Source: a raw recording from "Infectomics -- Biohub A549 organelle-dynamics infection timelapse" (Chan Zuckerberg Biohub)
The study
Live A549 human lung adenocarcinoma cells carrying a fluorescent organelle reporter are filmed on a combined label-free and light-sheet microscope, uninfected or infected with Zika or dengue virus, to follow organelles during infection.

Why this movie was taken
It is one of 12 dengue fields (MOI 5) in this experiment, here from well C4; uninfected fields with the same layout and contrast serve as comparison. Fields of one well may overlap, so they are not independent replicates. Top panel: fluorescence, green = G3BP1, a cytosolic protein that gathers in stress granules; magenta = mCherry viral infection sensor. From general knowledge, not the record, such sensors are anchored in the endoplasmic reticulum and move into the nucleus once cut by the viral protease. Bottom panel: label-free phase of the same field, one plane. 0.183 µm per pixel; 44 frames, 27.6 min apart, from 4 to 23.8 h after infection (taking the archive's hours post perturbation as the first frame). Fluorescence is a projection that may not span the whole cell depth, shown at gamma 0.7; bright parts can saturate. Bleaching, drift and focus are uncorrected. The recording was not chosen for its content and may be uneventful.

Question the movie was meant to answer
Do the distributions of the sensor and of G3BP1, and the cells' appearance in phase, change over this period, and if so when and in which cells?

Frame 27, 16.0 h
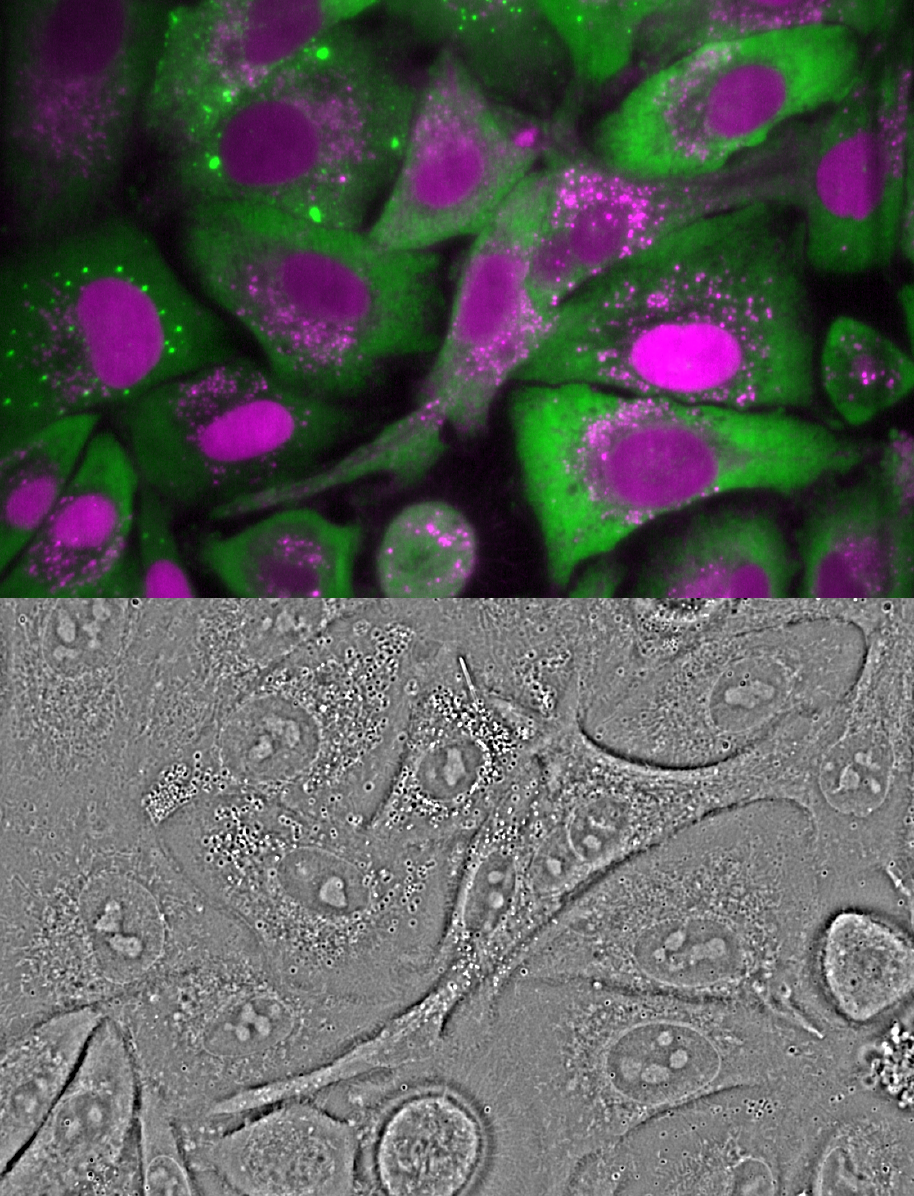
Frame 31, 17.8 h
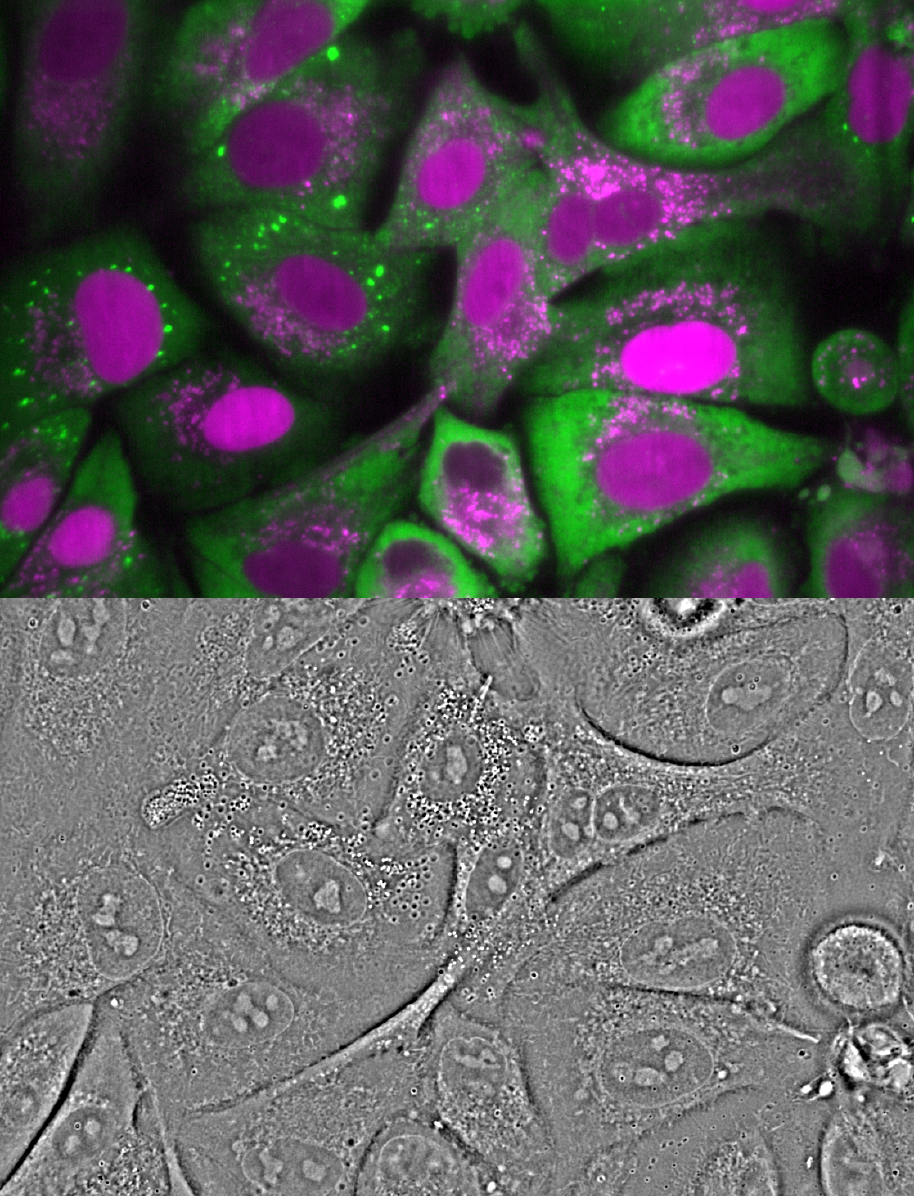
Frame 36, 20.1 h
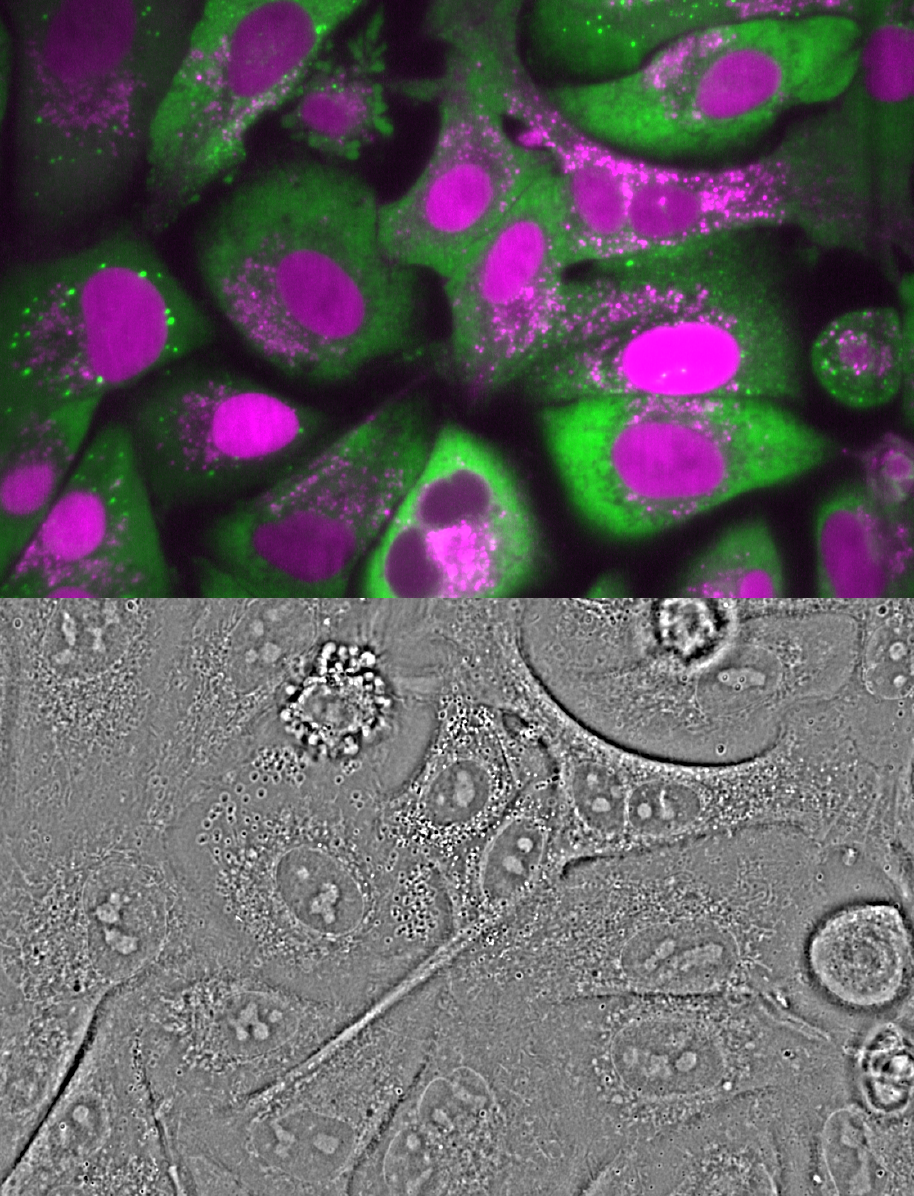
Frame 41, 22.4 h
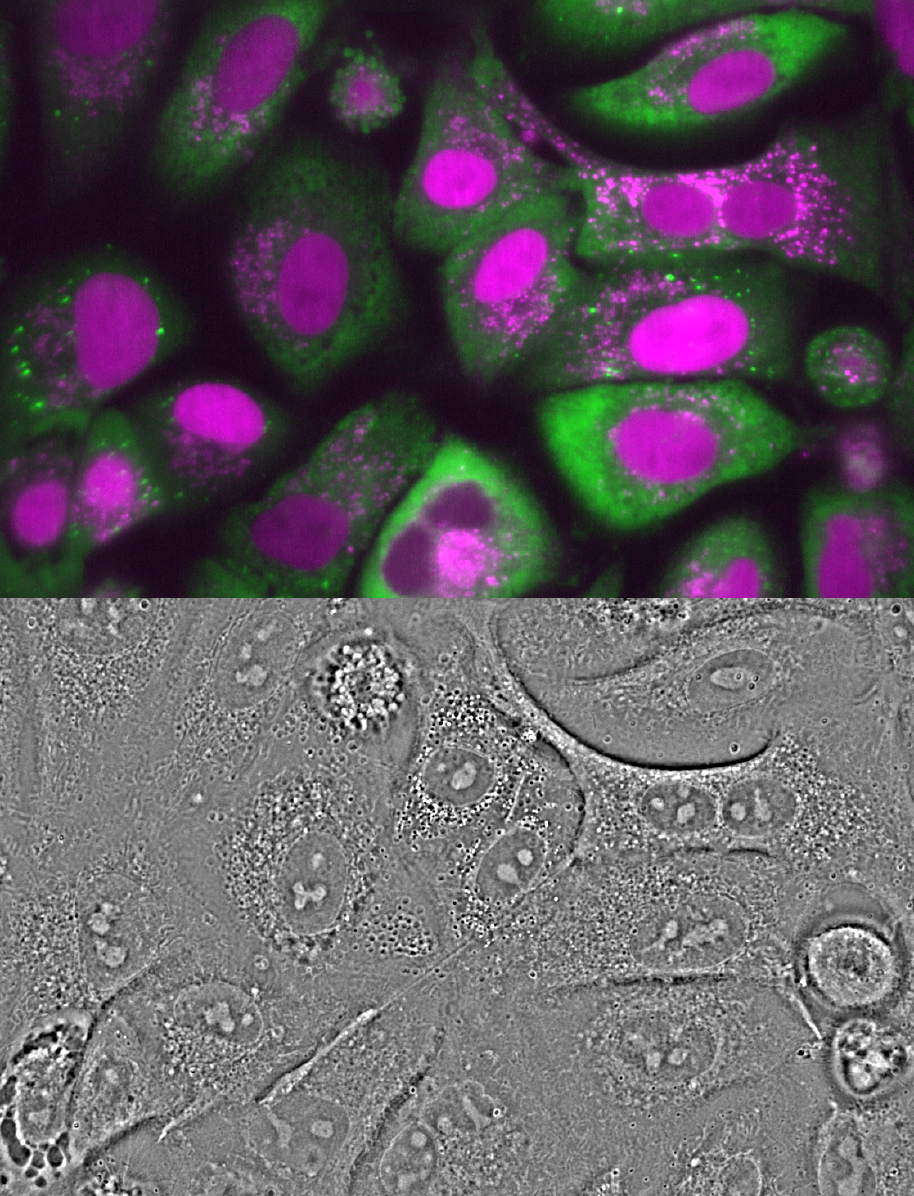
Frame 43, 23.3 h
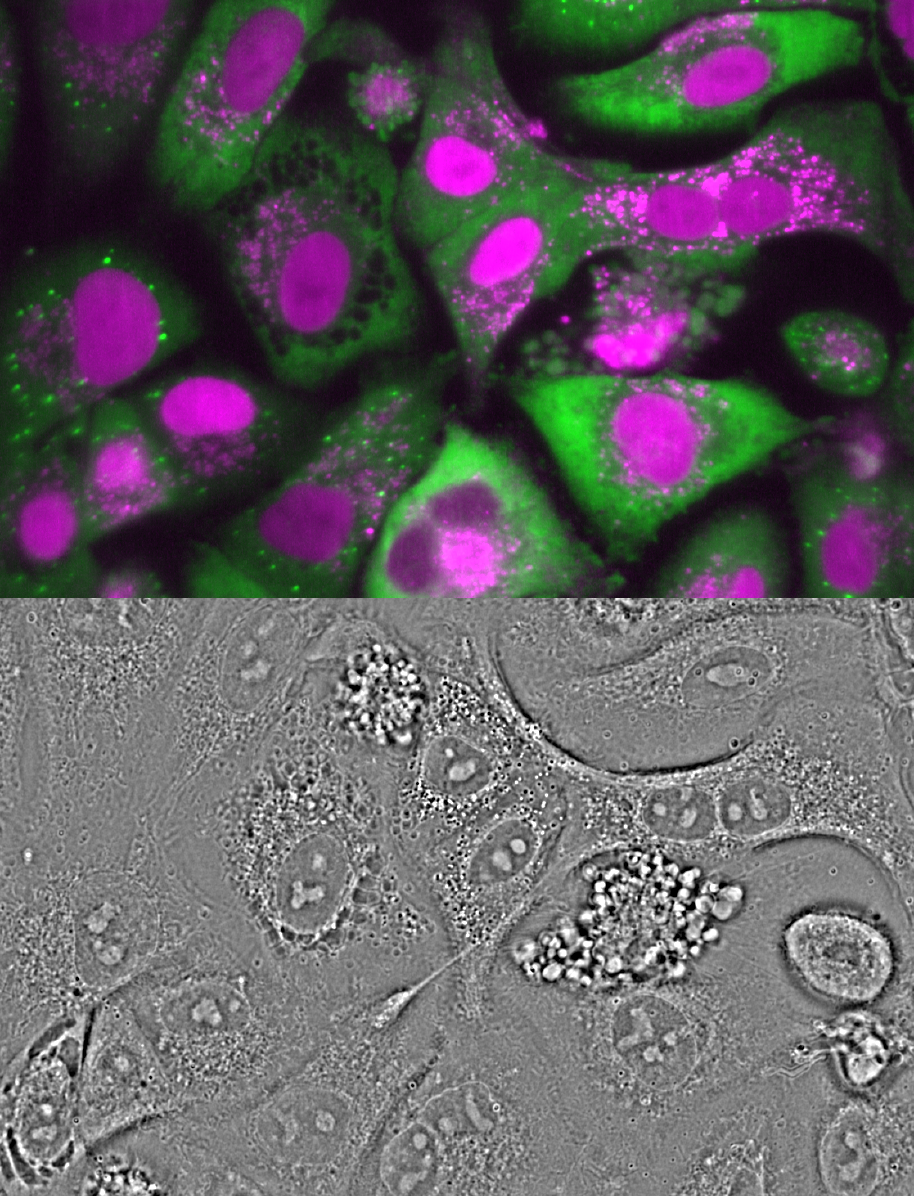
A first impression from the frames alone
Two separate stress-granule rounds in one cell with a near-saturated protease signal, then death. Seen: fine G3BP1 foci at 16.4-16.9 h, almost clear by 17.4 h, a second set at 20.6-22.0 h, few at 22.4 h, contraction at 22.9 h and blebbing at 23.3 h. The nuclear sensor is near saturation throughout, so a strong protease signal neither prevents granules nor locks them off. Known: PKR-eIF2α-GADD34 feedback can make granules cycle in hepatitis C-infected cells. Inference: a similar slow feedback operates here, with roughly 4 h between onsets. A focus change could hide some foci, but nearby puncta and the nucleus stay sharp.

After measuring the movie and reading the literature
Stress granules come twice before cell death
In one lung cell in a dengue-infected well, granules of the protein G3BP1 appeared, were gone for two frames and formed again before the cell died; one cell in a second dengue well did the same, but other granule-bearing cells had a single episode, and some of those died too.

What cannot be tested here comes first: there are no z-stacks and no readout of eIF2alpha, translation, PKR, GADD34 or RNase L, so the cause of what follows is open.

When translation stalls, idle messenger RNAs gather with G3BP1 into stress granules. In the oval-nucleus cell this appears to happen twice. Foci rise from about 10 to 38 and 44 at frames 28-29 (16.4-16.9 h), fall to 3-5 at frames 31-32, return faintly at frame 34 (41) and brightly at frame 37 (63). The interval is about 2.8 h by first faint foci, 4.1 h by first bright ones. Round one lasts 3 frames; round two lasts at least 8, with foci reaching about 1 µm2. The cell contracts at frame 42 and blebs at frame 43.

Could the projection make this? Not field-wide: one neighbour keeps its foci through the gap, and another gains as the target loses and loses as the target regains; phase stays sharp. A plane change at frame 34 makes the faint onset uncertain, and foci of this one cell leaving the projected depth is not formally excluded. Diffuse G3BP1 did not measurably rise in the gap, though the expected rise is too small to decide.

The pattern is not general. It occurs in 1 of 4 counted foci-bearing cells of this movie and clearly in 1 cell of C2, which also went on, off, on and died; that cell has no sensor, so its infection is not shown. No clear case was found in two more C4 fields, viewed in samples. Two uninfected movies showed no granules in the sampled frames. Both two-round cells died, but single-episode cells died too, so two rounds do not mark death.

Feedback through eIF2alpha and GADD34 is inference; two unequal rounds are not a cycle. An early pulse and a separate pre-death stress would look alike. RNase L bodies, known in A549 (PMC7008361), are possible, but shape did not separate the target's rounds, its first round also had smoother cytoplasm, and C2 showed no smoothing or enlargement in round two. The sensor adds only that protease cleavage preceded the first foci by 7-8 h in one cell; its signal is clipped.

There is no source paper. The nearest paper opened, PMC5225315, mentions sporadically oscillating granules with dengue in Huh7. What is left as new is the timing in A549 beside a protease sensor: a new case of a known kind.

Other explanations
1. RNase L-dependent bodies (RLBs) for one or both rounds, about 0.25. For: A549 cells form small round G3BP1-positive RLBs on dsRNA and RNase L reduces SGs to RLB size (PMC7008361); the target's second-round foci are persistent in smoother cytoplasm at frames 37-39 (0.08-0.09 versus 0.11 before). Against: eccentricity does not separate the target's rounds (0.58-0.73 versus 0.56-0.71); its first round also had smoother cytoplasm (0.093-0.106) yet dissolved; in C2 the second round is not smoother than before (0.099-0.115 versus 0.112-0.115), nor clearly larger (0.48-0.75 versus 0.60-0.66 µm2); foci reach 1 µm2.
2. Two unrelated stresses, e.g. an early pulse and late pre-death stress, about 0.2: fits the unequal rounds and cannot be separated from feedback.
3. Focus or projection, about 0.07: neighbours exclude a field-wide cause; a shift of this one cell's foci out of the projected depth is not formally excluded without z-stacks.
4. Medium, temperature or light stress, about 0.1: onsets differ between cells (frames 16, 24, 28, 30) and sampled uninfected fields lack foci; one round cell does gain foci with round two at frame 34.
5. Another cell overlapping the target, below 0.02: nucleus tracked through frames 16-41.

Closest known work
Nearest opened: PMC5225315 (Roth 2017, passages). No SGs by eIF3B in DENV-infected Huh7, but it states the group had earlier found 'few sporadically oscillating SGs' with DENV. Same: dengue, on-off SGs. Left as new: A549, a protease sensor in the same cell, and two unequal rounds timed before death.
PMC3873964 (Ruggieri 2012, 'Dynamic oscillation of translation and stress granule formation mark the cellular response to virus infection'; NOT opened, cited): likely the direct precedent; its HCV/PKR/GADD34 details are from memory.
PMC7008361 (Burke 2020, passages): RLBs in A549 after poly(I:C), SGs shrunk to RLB size by RNase L; same line and marker, no dengue two-round pattern in the passages read. It also summarises a GADD34 model of periodic SG disassembly.
PMC13497286 (passages): live G3BP1 imaging with MHV/SFV, population averages; not dengue.
PMC10653888 (abstract only): PKR-dependent eIF2alpha phosphorylation in DENV/ZIKV.
PMC8177694 (abstract only): RNase L and dengue mRNA, single-cell heterogeneity.

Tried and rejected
Field-wide focus loss as the cause of the gap: rejected. A 4 h interval by first faint foci: rejected, they return at frame 34. Whole-field counts as prevalence: dominated by texture objects (about 150-300), used only as a flat control. Shape as an SG-versus-RLB test: target rounds not separated; C2 eccentricity slightly lower in round two (0.76-0.80 versus 0.64-0.74) but its plane changes at frame 19. Cytoplasmic smoothing as an RLB sign: does not repeat in C2. Diffuse-pool rise during the gap: not seen, too small to decide. Sensor dips between rounds: unreadable, clipped; nuclear tracking failed at frames 42-43. Second C2 cell: not counted.

